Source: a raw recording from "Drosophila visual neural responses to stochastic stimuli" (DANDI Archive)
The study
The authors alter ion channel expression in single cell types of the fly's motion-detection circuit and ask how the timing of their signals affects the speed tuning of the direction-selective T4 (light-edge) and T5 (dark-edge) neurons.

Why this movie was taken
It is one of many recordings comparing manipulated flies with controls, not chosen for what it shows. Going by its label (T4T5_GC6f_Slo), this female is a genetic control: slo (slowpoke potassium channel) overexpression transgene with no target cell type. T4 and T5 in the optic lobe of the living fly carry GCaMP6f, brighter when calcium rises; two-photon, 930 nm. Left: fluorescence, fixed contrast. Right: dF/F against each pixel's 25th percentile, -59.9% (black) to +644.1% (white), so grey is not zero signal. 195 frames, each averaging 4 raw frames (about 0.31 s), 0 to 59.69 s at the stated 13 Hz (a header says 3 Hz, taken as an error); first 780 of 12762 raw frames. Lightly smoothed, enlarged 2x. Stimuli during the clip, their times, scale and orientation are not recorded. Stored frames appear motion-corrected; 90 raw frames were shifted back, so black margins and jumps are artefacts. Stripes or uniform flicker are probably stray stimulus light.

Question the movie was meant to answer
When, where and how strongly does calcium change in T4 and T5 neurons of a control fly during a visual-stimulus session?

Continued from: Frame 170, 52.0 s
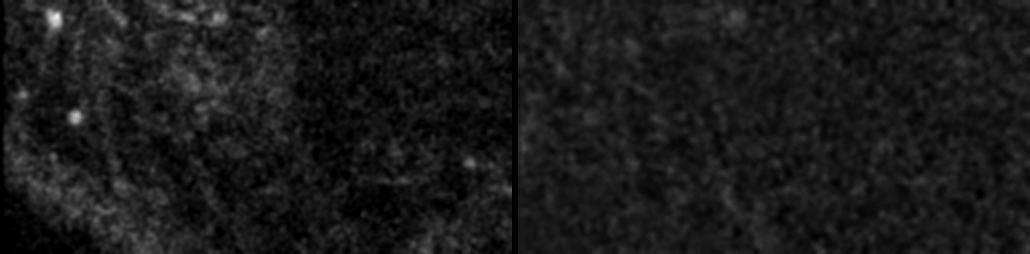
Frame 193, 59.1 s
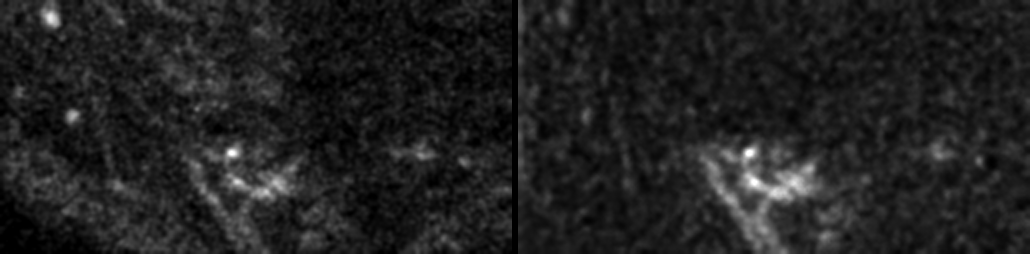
T4 and T5 show brief local activity and then a new burst that starts at the lower tissue margin. dF/F is near flat until 55.4 s, apart from faint rises such as a thin neurite at 53.2 s. From 55.7 to 56.3 s a pair of neurites beside the compact profiles is clearly active, with a slight rise in the edge band, and at 57.2 to 57.5 s a small neuropil patch and the fibre below it rise weakly. A spot at the lower margin appears at 58.5 s and strengthens at 58.8 s as a fibre lights up. By 59.1 s activity has moved up into a branched arbor with two bright spots, probably dendrites or terminals, with a long fibre and a shorter branch converging below it. Depolarisation probably admits calcium along connected or bundled neurites.

These neurites match those active at 10.8 to 11.1 s, 48.0 s earlier, and the small patch and fibre before them resemble those at 8.9 s. The same motion has therefore probably been presented again, though its timing is unrecorded. The compact profiles shift together only slightly, too little to create the arbor, but the steady one is dimmer than before, so depth may have drifted slowly.

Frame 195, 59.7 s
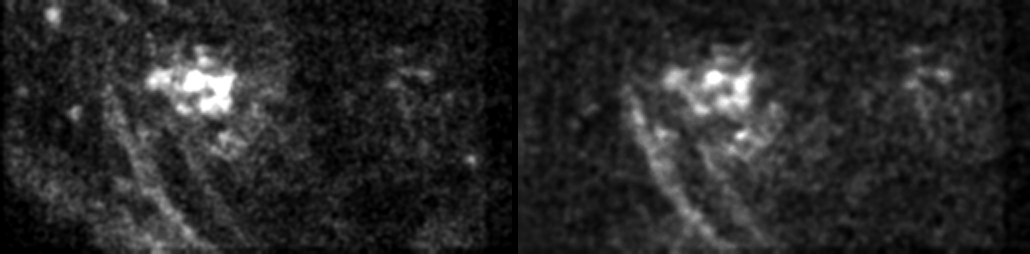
Activity sweeps through neighbouring T4 and T5 groups, recruiting new neurites ahead while those behind fall toward rest. The lower arbor fades by 59.4 s as a compact cluster beside its upper spot peaks and two patches appear further up. By 59.7 s the activity has become a large, mottled cluster, probably dendrites or terminals, with GCaMP6f several times baseline, while only a weaker remnant is left below. The fibres hand over too: the first weakens as a parallel one nearer the edge band brightens, as expected if different cells' axons are excited in turn.

This is almost the same sequence, through the same cluster and fibres, as at 11.4 to 11.7 s, 48.0 s earlier. It shares its upward order with 22.8 to 23.4 s and opposes the 34.2 and 46.5 s sweeps. Such exact recruitment suggests that a repeated stimulus, probably an edge moving the same way, drives a fixed set of cells. The small patch near the steady profile advances too, so one edge may be driving both regions, though stimulus timing is unknown. The compact profiles nearly hold their places, excluding sideways drift.

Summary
T4 and T5 compare differently delayed inputs from neighbouring points of the eye, so motion in a preferred direction depolarises them and admits calcium, which GCaMP6f reports. In this control fly most neurites rest near baseline (0.0 s, 38.2 s), and calcium rises in bursts.

Weak local patches at 0.6, 1.2 and 5.2 s precede the first strong burst, from 8.0 s. Within it an intense sweep climbs from the lower neuropil at 10.5 s to the upper tissue margin at 12.3 s, and rest returns by 13.5 s. From 22.5 s activity climbs again, more obliquely, until 24.0 s, while a lower bar stays active from 23.7 to 26.2 s. From 33.2 to 35.4 s activity sweeps the opposite way, from the upper margin to the lower, and a similar sweep follows at 45.2 to 47.1 s, with scattered activity until 51.1 s. From 58.5 s the first upward sweep is repeated through the same neurites, 48.0 s after its first appearance, when the clip ends. Moving edges crossing a retinotopic map would explain these sweeps.

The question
The movie answers this partly. Calcium rises in five main bursts, from about 8, 22, 33 (weakly from 31), 45 and 58.5 s, separated by quiet. It rises in the upper clusters, lower neuropil, separate neuropil region and thin neurites, commonly to several times baseline. The 11.7, 23.4, 34.2, 46.5 and 59.7 s frames show this best, against rest at 21.2 and 38.2 s. Three other control flies burst near 12, 24, 34 and 46 to 47 s too, so the bursts are very probably stimulus-driven.

Stimulus times are missing, so direction and speed tuning cannot be established. T4 cannot be separated from T5, nor layers assigned. Sideways shifts make amplitudes less reliable, mainly at 12.0, 23.7 to 25.5 and 27.1 s. Falls by half in about 0.3 s are within GCaMP6f's reach (PMC5138832), so defocus is not needed to explain them. One control clip says nothing about slo.

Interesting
First, the neuropil is recruited in opposite orders, upward at 10.5 to 12.3, 22.5 to 24.0 and 58.5 to 59.7 s, and inward from the upper margin at 33.2 to 35.4 and 45.2 to 47.1 s. The last upward sweep reproduces the first almost group by group. Parallel fibres hand over in turn, consistent with the ordered axon bundles of the second optic chiasm (PMC6797552). I am confident of the orders and the repeat, less of the cause. Aligning regional delays to logged edge directions, with subtype-specific drivers, would test it.

Second, the lower bar lights at 22.8 s, dims at 23.4 s and then stays active for over two seconds while neighbours fade sooner. It may receive prolonged input or clear calcium slowly. Confidence in sustained calcium is moderate, because its shape persists through the shifts. Repeated brief and long stimuli, with voltage imaging, would separate these.

Third, sideways shifts cluster in bursts (12.0, 23.7 to 25.5 and 27.1 s). The fly may move in response to the stimulus, or the motion correction may have been misled by the bright activity. Confidence is low. Filming the fly and co-expressing a calcium-insensitive red marker would help.

